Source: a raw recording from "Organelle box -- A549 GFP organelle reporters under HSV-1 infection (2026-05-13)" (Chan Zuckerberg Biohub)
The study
Live A549 human lung adenocarcinoma cells, each well carrying one GFP-tagged organelle marker, are filmed uninfected or with mCherry-tagged herpes simplex virus 1 (HSV-1) at MOI 3, on a spinning-disk confocal.

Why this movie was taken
It is one of 15 fields of the infected well with the ribosome marker; 8 uninfected fields (well A5) are the control. Nobody chose it for what it shows. Four panels show one field: top left, GFP-tagged RPL36 (ribosomes), a maximum projection that may not span the cells' whole depth; top right, label-free phase computed from brightfield, one plane; bottom left, the virus's mCherry, which fills infected cells, one plane; bottom right, Hoechst (DNA), one plane. There are 8 frames, 3 h apart, from 0 to 21 h after virus was added; 0.352 µm per pixel. Cells can move, divide or detach unseen between frames. Fluorescence is reduced in size, with gamma 0.7 and fixed contrast; the brightest parts can saturate. Bleaching, drift and focus are not corrected. Fields of one well may overlap and are not independent replicates.

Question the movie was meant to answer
What, if anything, changes in the ribosome marker, cell shape, viral mCherry and DNA over 21 h after HSV-1 is added, and how does this compare with uninfected cells?

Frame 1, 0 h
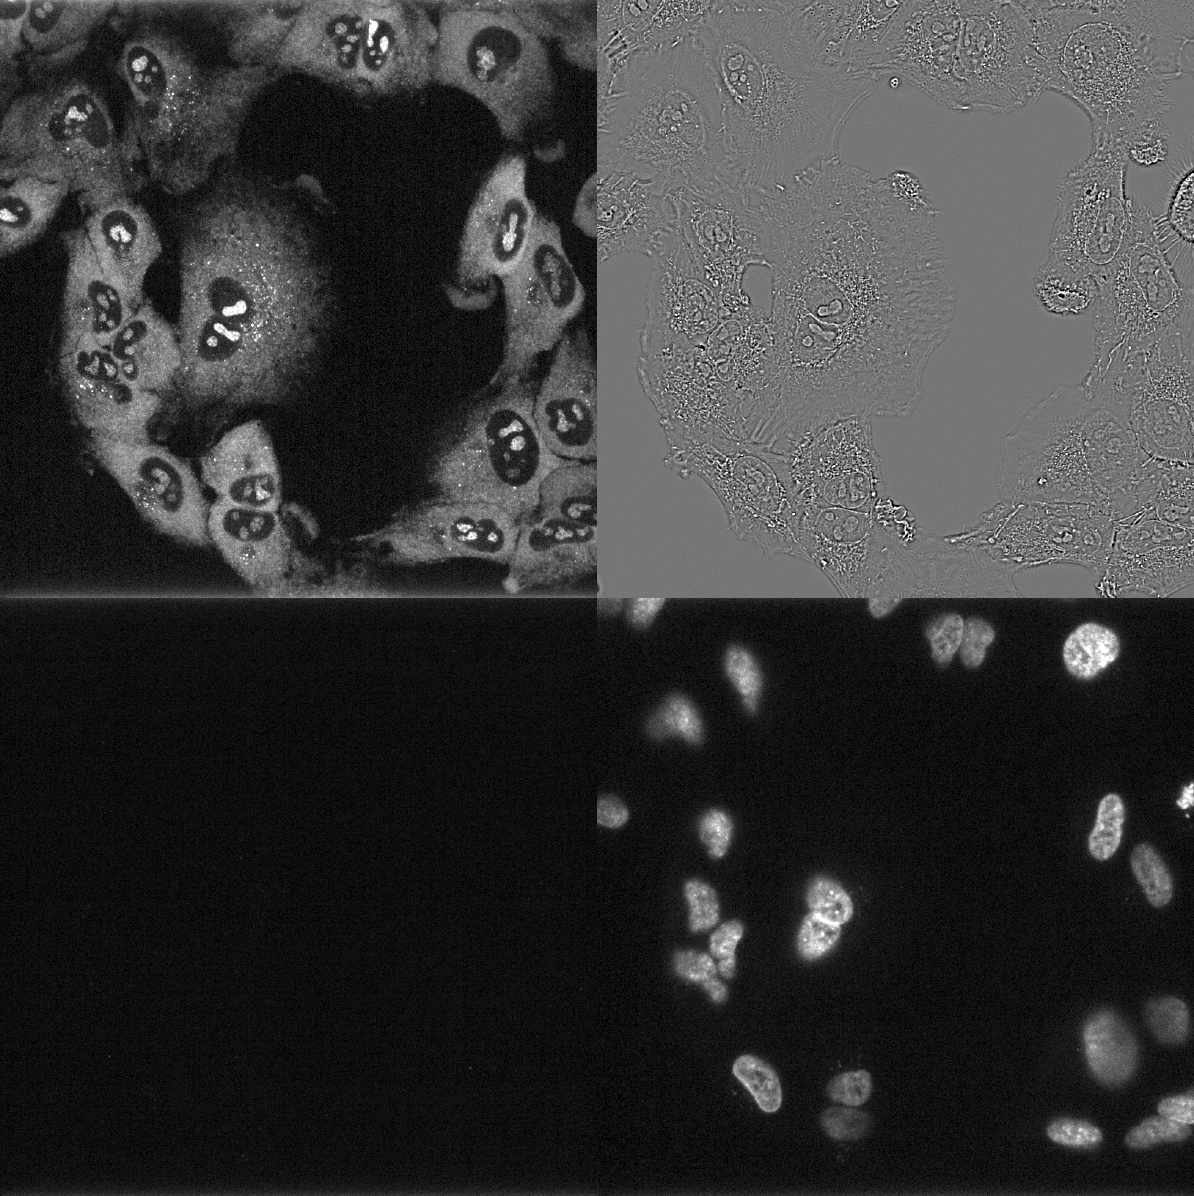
These A549 lung cells are building ribosomes much as uninfected cells do. RPL36, a protein of the large ribosomal subunit, is made in the cytoplasm, imported into the nucleus and assembled onto rRNA in nucleoli before the subunits are exported. The frame shows this distribution, and the uninfected well shows the same: several compact, bright nucleoli per nucleus, dark nucleoplasm through which subunits pass, and a cytoplasm full of diffuse ribosomes. Small cytoplasmic GFP puncta are also present here and in uninfected cells; their identity is uncertain.

The cells are flat and adherent, forming islands around bare substrate, and one very broad cell appears to hold two abutting nuclei. Hoechst shows mostly oval or lobed nuclei with textured chromatin. At one edge, a rounded cell with retraction fibres and compact, bright DNA is probably in mitosis, though early death is possible. A few free margins carry crinkled crescents that contain RPL36 but no nucleus, probably ruffling or retracting cell edges; uninfected cells have similar ones.

Viral mCherry is absent, as expected before viral genes are expressed, so it cannot yet show which cells the virus has entered. In other work, HSV-1 replicates its DNA in the nucleus, displaces chromatin, remodels nucleoli and degrades host mRNA while keeping ribosomes for viral translation. The experiment asks whether ribosome distribution, DNA and cell shape follow that course here.

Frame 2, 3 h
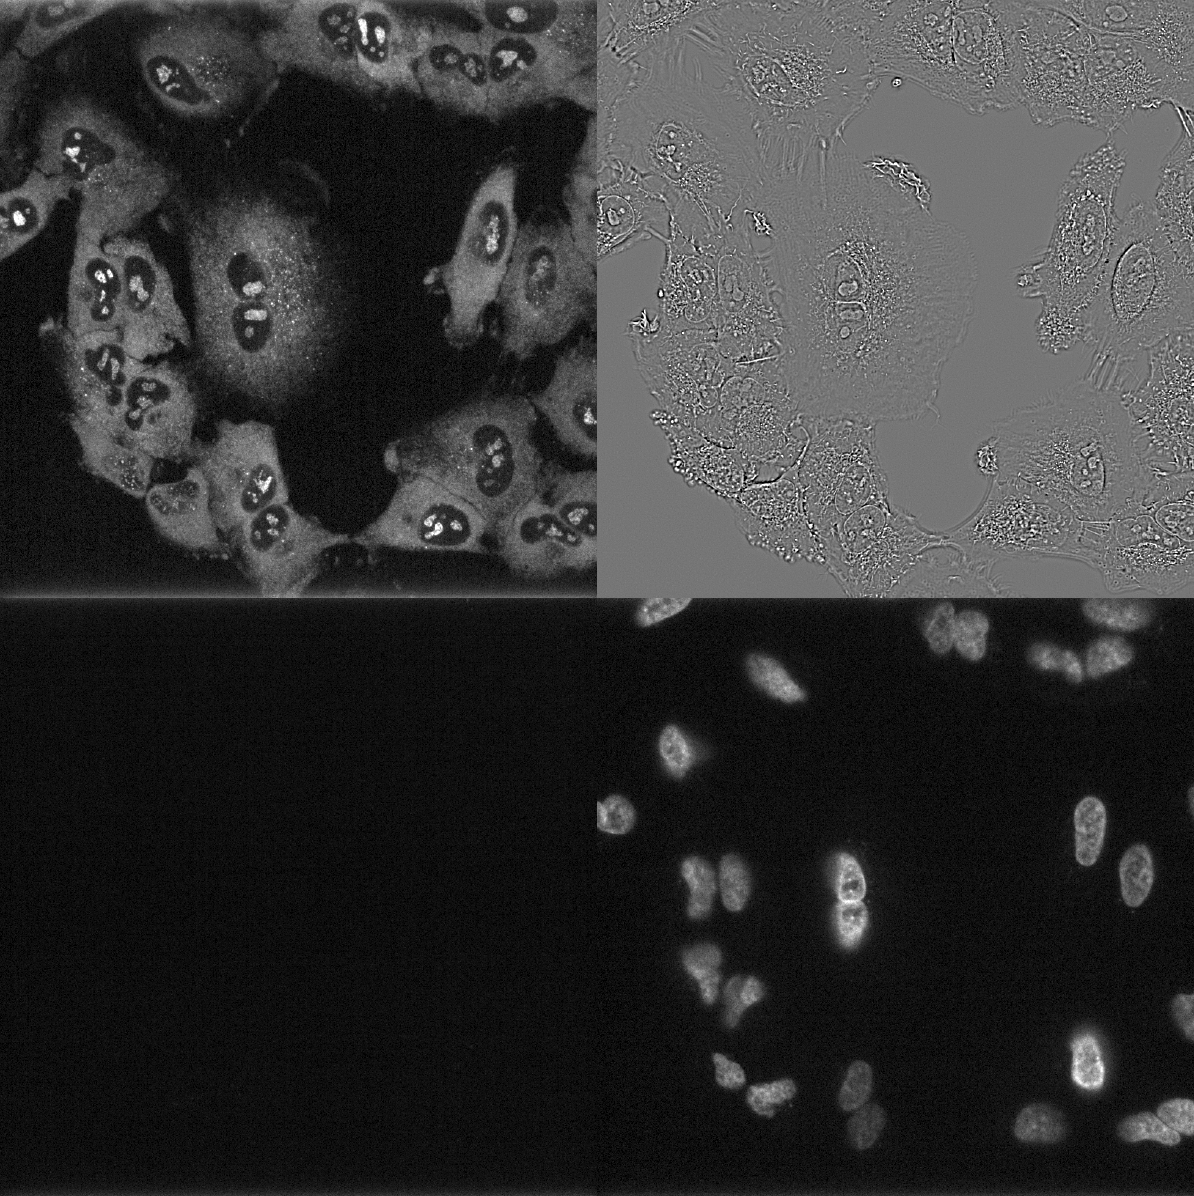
The cells are still growing and dividing, and no viral gene product is detectable yet. Two divisions probably finished in this interval. A large cell near the top, with one big, bright nucleus at 0 h, is replaced by two cells with smaller nuclei. At the lower left edge, one oval nucleus gives way to two small, irregular ones. In this second pair RPL36 forms many small, weak spots against a less dark nucleoplasm, as expected when nucleoli are reassembling after mitosis. The outcome of the rounded cell at the edge cannot be followed.

Most other cells keep bright, compact nucleoli, so ribosome assembly shows no general disruption. One nucleus on the right has a sharper outline in phase and a dim, diffuse nucleolus, but it was already dim at 0 h and may not reflect infection.

Viral mCherry is still absent. Virus may already have entered, with its reporter not yet made in detectable amounts. Cells also migrate, and two islands now touch across the lower gap.

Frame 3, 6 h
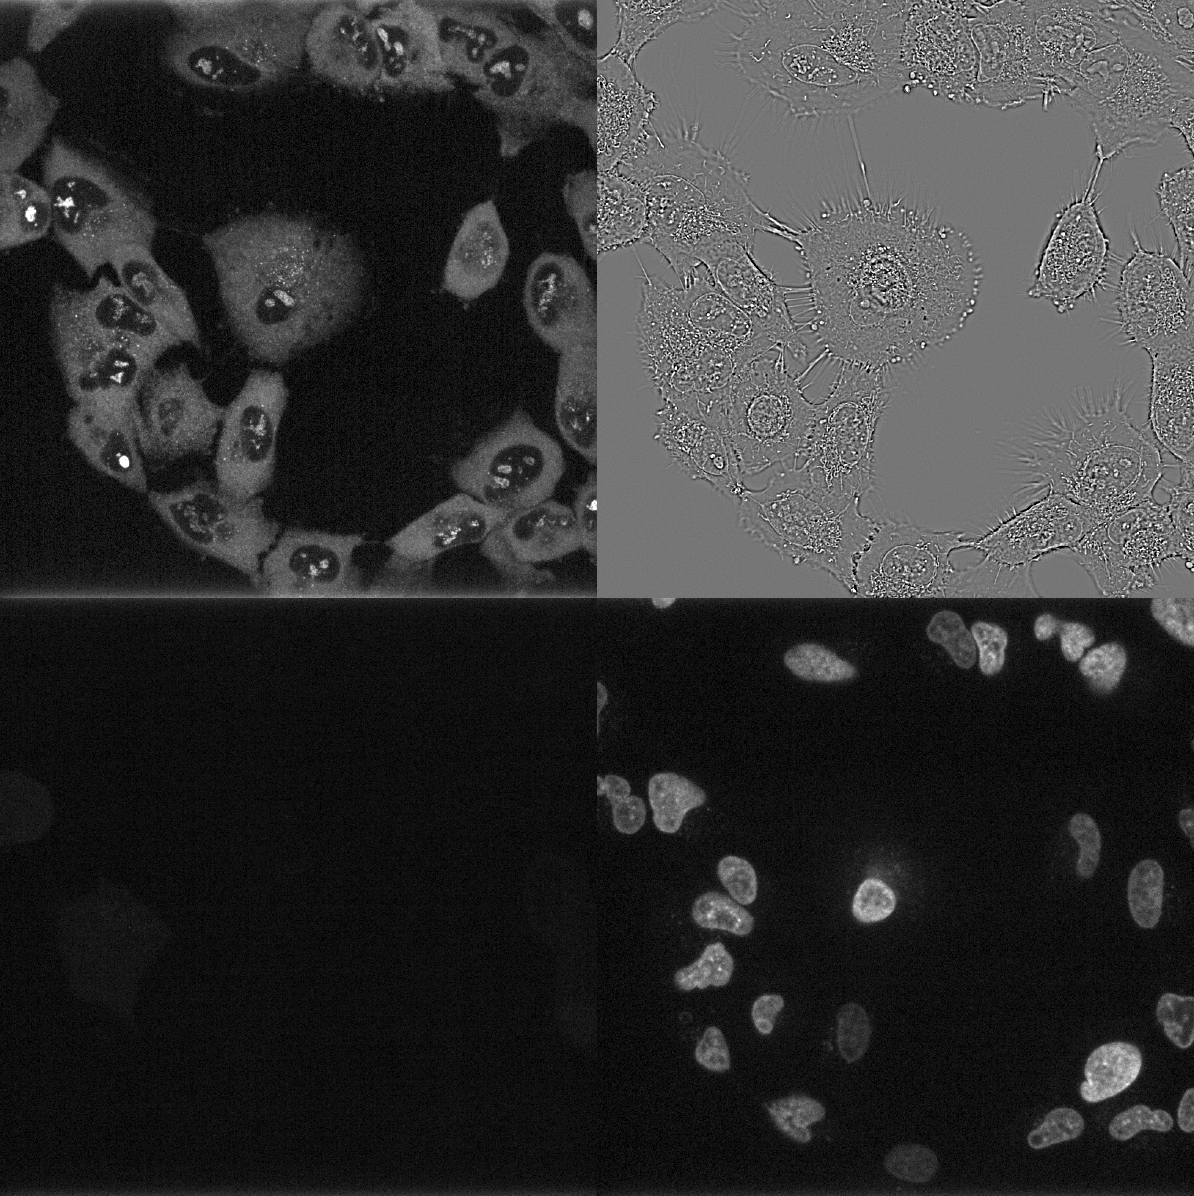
Viral gene expression has begun in a minority of cells, and its first nuclear effects are just visible: very faint mCherry fills a patch of the left island, a cell at the left edge and cells at the right edge. These cells must have been entered earlier, with reporter only now accumulating. Unlabelled cells may still be infected but slower.

Most nuclei, including some labelled ones, still hold compact RPL36-rich nucleoli, but disruption is starting unevenly. In the lower right-edge cell, which carries mCherry, RPL36 is broken into small spots and Hoechst has moved into a rim and strands around dark spaces, as expected when replication compartments begin to displace chromatin. In the labelled left patch, one nucleus has frayed nucleoli while its neighbour keeps compact ones. The elongated nucleus above the right-edge cell also has meshlike RPL36, but it was already atypical.

Many cells have pulled in their margins, leaving retraction fibres and beaded edges, while cells in two uninfected fields have spread further. The broad central cell is rounder and less spread, and a spindle-shaped neighbour has shrunk, its RPL36 pattern blurring, probably because a thicker cell superimposes cytoplasm on its nucleus. Infection could loosen adhesion before reporter is visible, though these two cells lack clear mCherry.

The central cell shows one nucleus instead of two abutting ones; stacking, departure of a cell or replacement cannot be distinguished.

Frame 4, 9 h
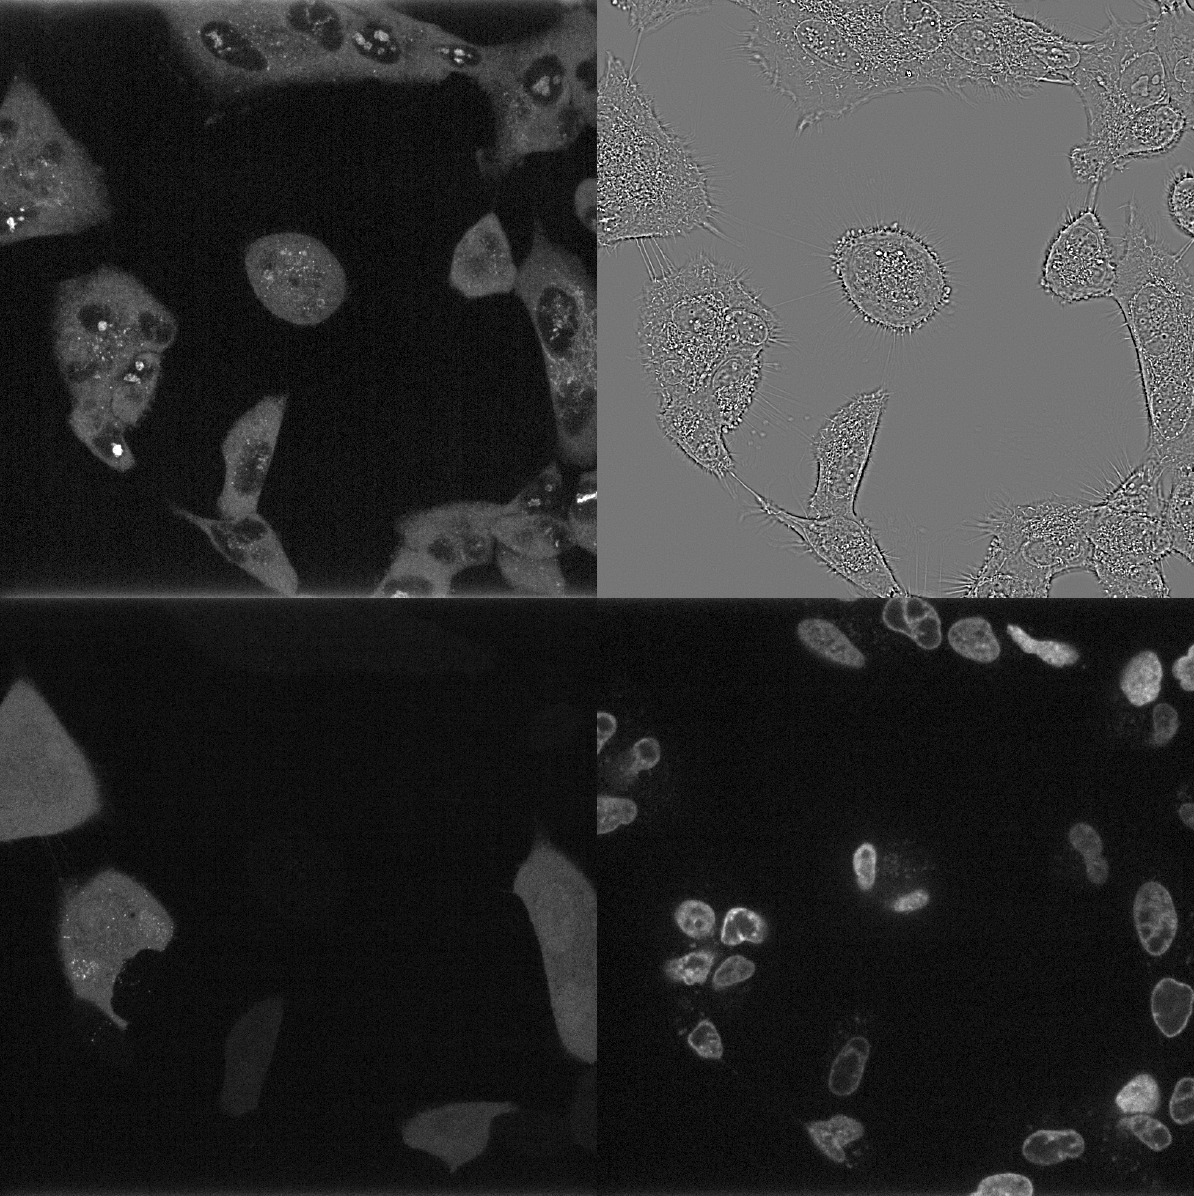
Infection has spread into its nuclear phase: several more nuclei now have Hoechst pushed into a thin rim or strands around dark interiors, as expected when HSV-1 replication compartments grow and displace host chromatin. mCherry is detectable over about 40% of nuclei and has risen strongly in the left cells, the long right-hand cell and a lower-right cell. A lower-central cell and a lobed nucleus at the top are already hollow while mCherry is faint, so the reporter's brightness does not track nuclear stage.

RPL36 has lost many bright nucleoli in labelled cells, leaving dim or fragmented spots; about half of nuclei keep a compact one, against 70-93% in uninfected fields. A nearly mCherry-dark neighbour notched into the left island keeps clear ones. This suggests impaired ribosome assembly, while cytoplasmic RPL36 persists.

In both left groups and the top group, cells with separate borders at 6 h now share a smooth mCherry level around three or more nuclei. Fusion could explain this, but touching infected cells at similar levels could look the same.

Margins keep retracting and islands separate, unlike uninfected cells, which continue to fill space. The central cell has contracted from about 2,250 to 990 µm², now with just-detectable mCherry and a Hoechst rim in one nucleus, so it is probably infected. Its two nuclei make simple stacking at 6 h more plausible, though division is not excluded.

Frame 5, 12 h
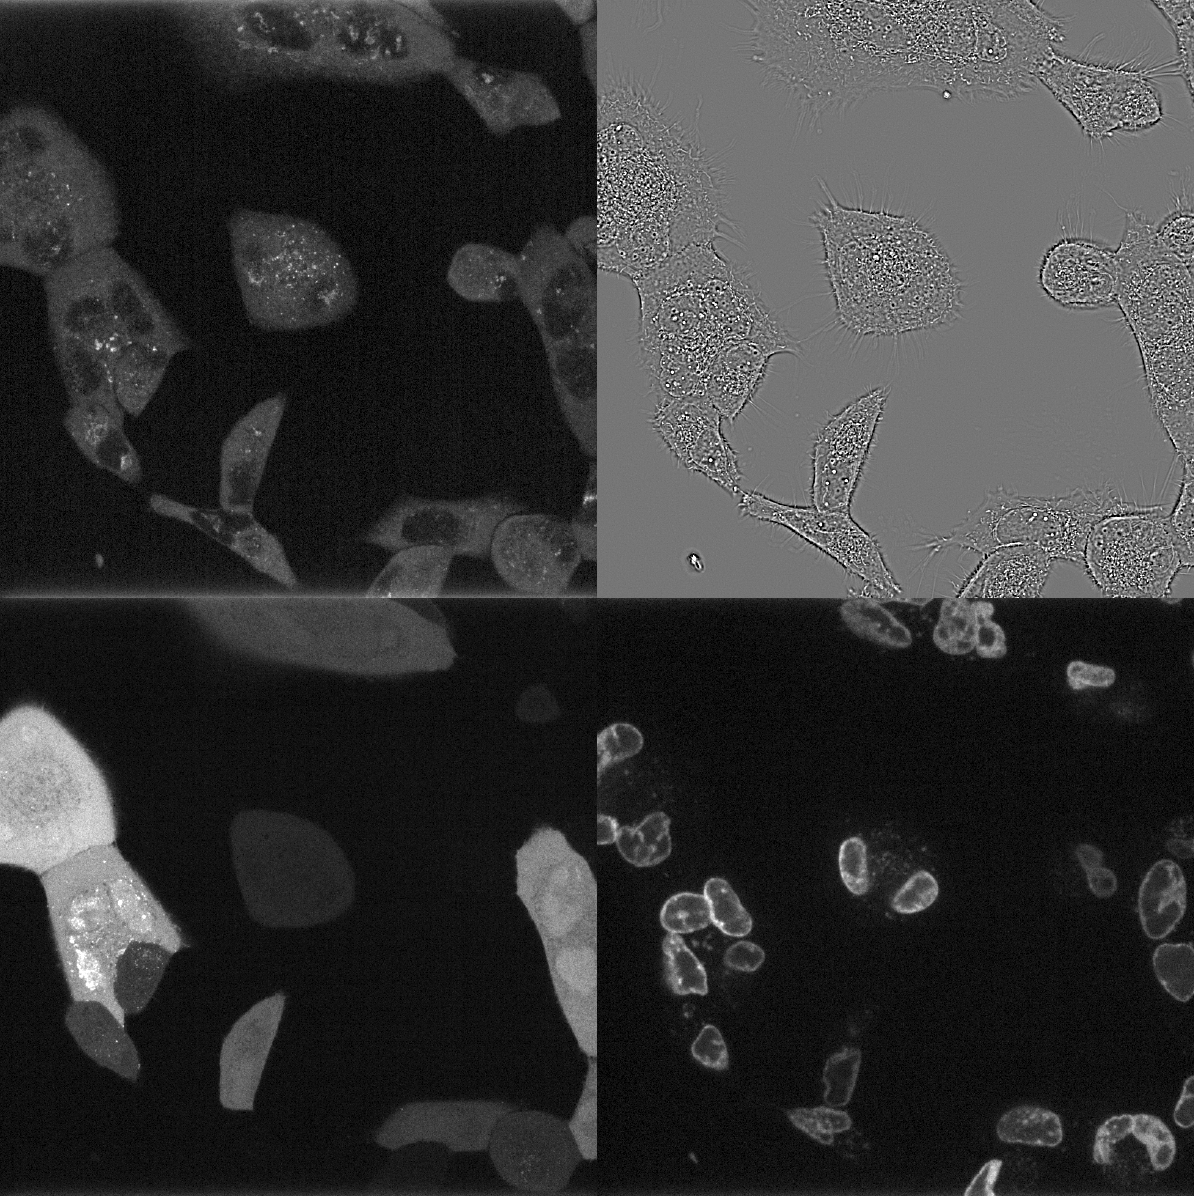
HSV-1 gene expression has now spread to most cells, and the loss of nucleolar RPL36 has followed it: mCherry covers over four fifths of nuclei, and only about a third keep a compact nucleolus, while uninfected nucleoli are unchanged. The neighbour notched into the left island and the cell below it kept bright nucleoli at 9 h. Both now carry clear but modest mCherry, and their RPL36 is reduced to dim spots or strands. Ribosome assembly is probably failing early in reporter accumulation. Cytoplasmic RPL36 persists, so existing ribosomes could still serve viral translation, but it has dimmed by about a third since 0 h, which uninfected cells have not done. More nuclei have Hoechst at the rim, including both in the central cell, consistent with growing replication compartments.

That cell's mCherry has risen clearly, which makes infection a likely cause of its earlier contraction, yet it has since spread back to about 1,500 µm². A crumpled nucleus near the bottom still lacks clear mCherry.

The two left groups now touch but keep sharply different mCherry levels, so they have not freely mixed cytoplasm. Within each, and in the brightening top group where nuclei cluster, fusion remains possible. The left island's bright mCherry patches lie mainly over its Hoechst-rimmed nuclei, with smaller spots between them; what they contain is unknown.

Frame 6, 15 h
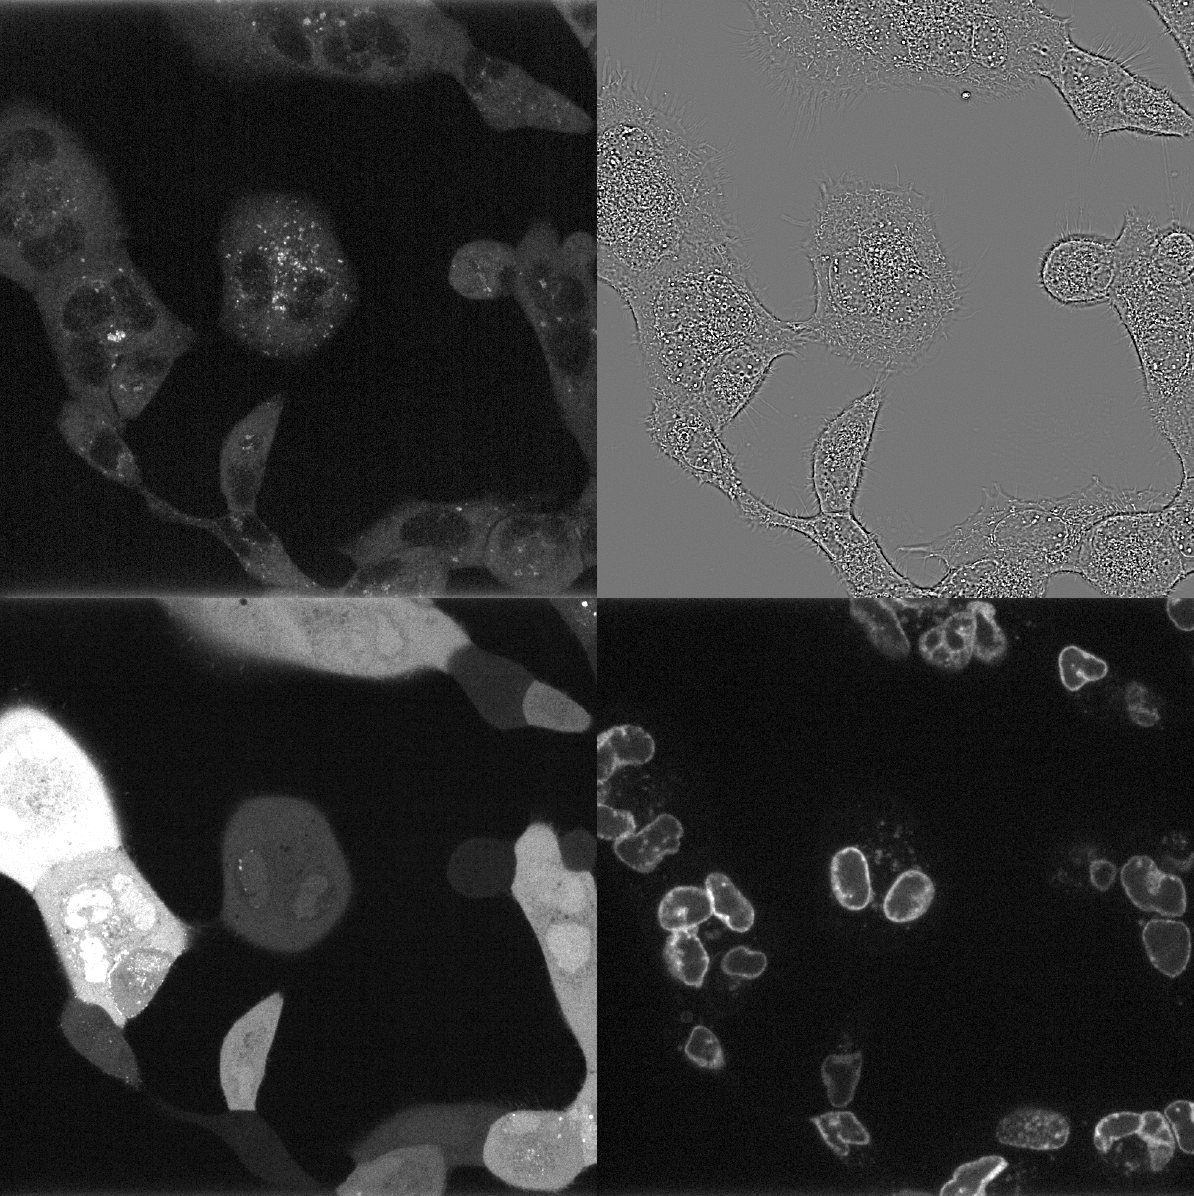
HSV-1 has now switched on its reporter in nearly every cell, and infection continues without obvious mass detachment. The rounded right-hand cell and the cell with the crumpled nucleus near the bottom now carry faint mCherry, so both were late rather than clearly spared.

The left island's bright mCherry patches now fill most of its Hoechst-rimmed nuclei. The central cell's two nuclei have enlarged in section from about 190 to 280 µm², show marginal DNA, and also hold more mCherry than the cytoplasm. They are larger than in the fully spread cell at 3 h, so flattening alone is an unlikely cause. In Vero cells, HSV-1 nuclei also enlarge at 12 to 16 h (PMC6832731), and growing replication compartments probably explain it here. Whether mCherry gathers in them is a guess.

Most nuclei appear as dark areas with few or no bright nucleoli, consistent with continued failure of ribosome assembly. Cytoplasmic RPL36 persists but has fallen to a little over half its starting brightness, while uninfected cells hold theirs; ribosome loss, reduced synthesis of the tagged protein, or both could explain this. The central cell has more conspicuous RPL36 puncta, possibly aggregates or ribosomes in degradative compartments. It has regained its 6 h area and nearly reached the left island, so its earlier contraction was reversible. Sharp mCherry steps persist between touching cells, arguing against free cytoplasmic mixing there.

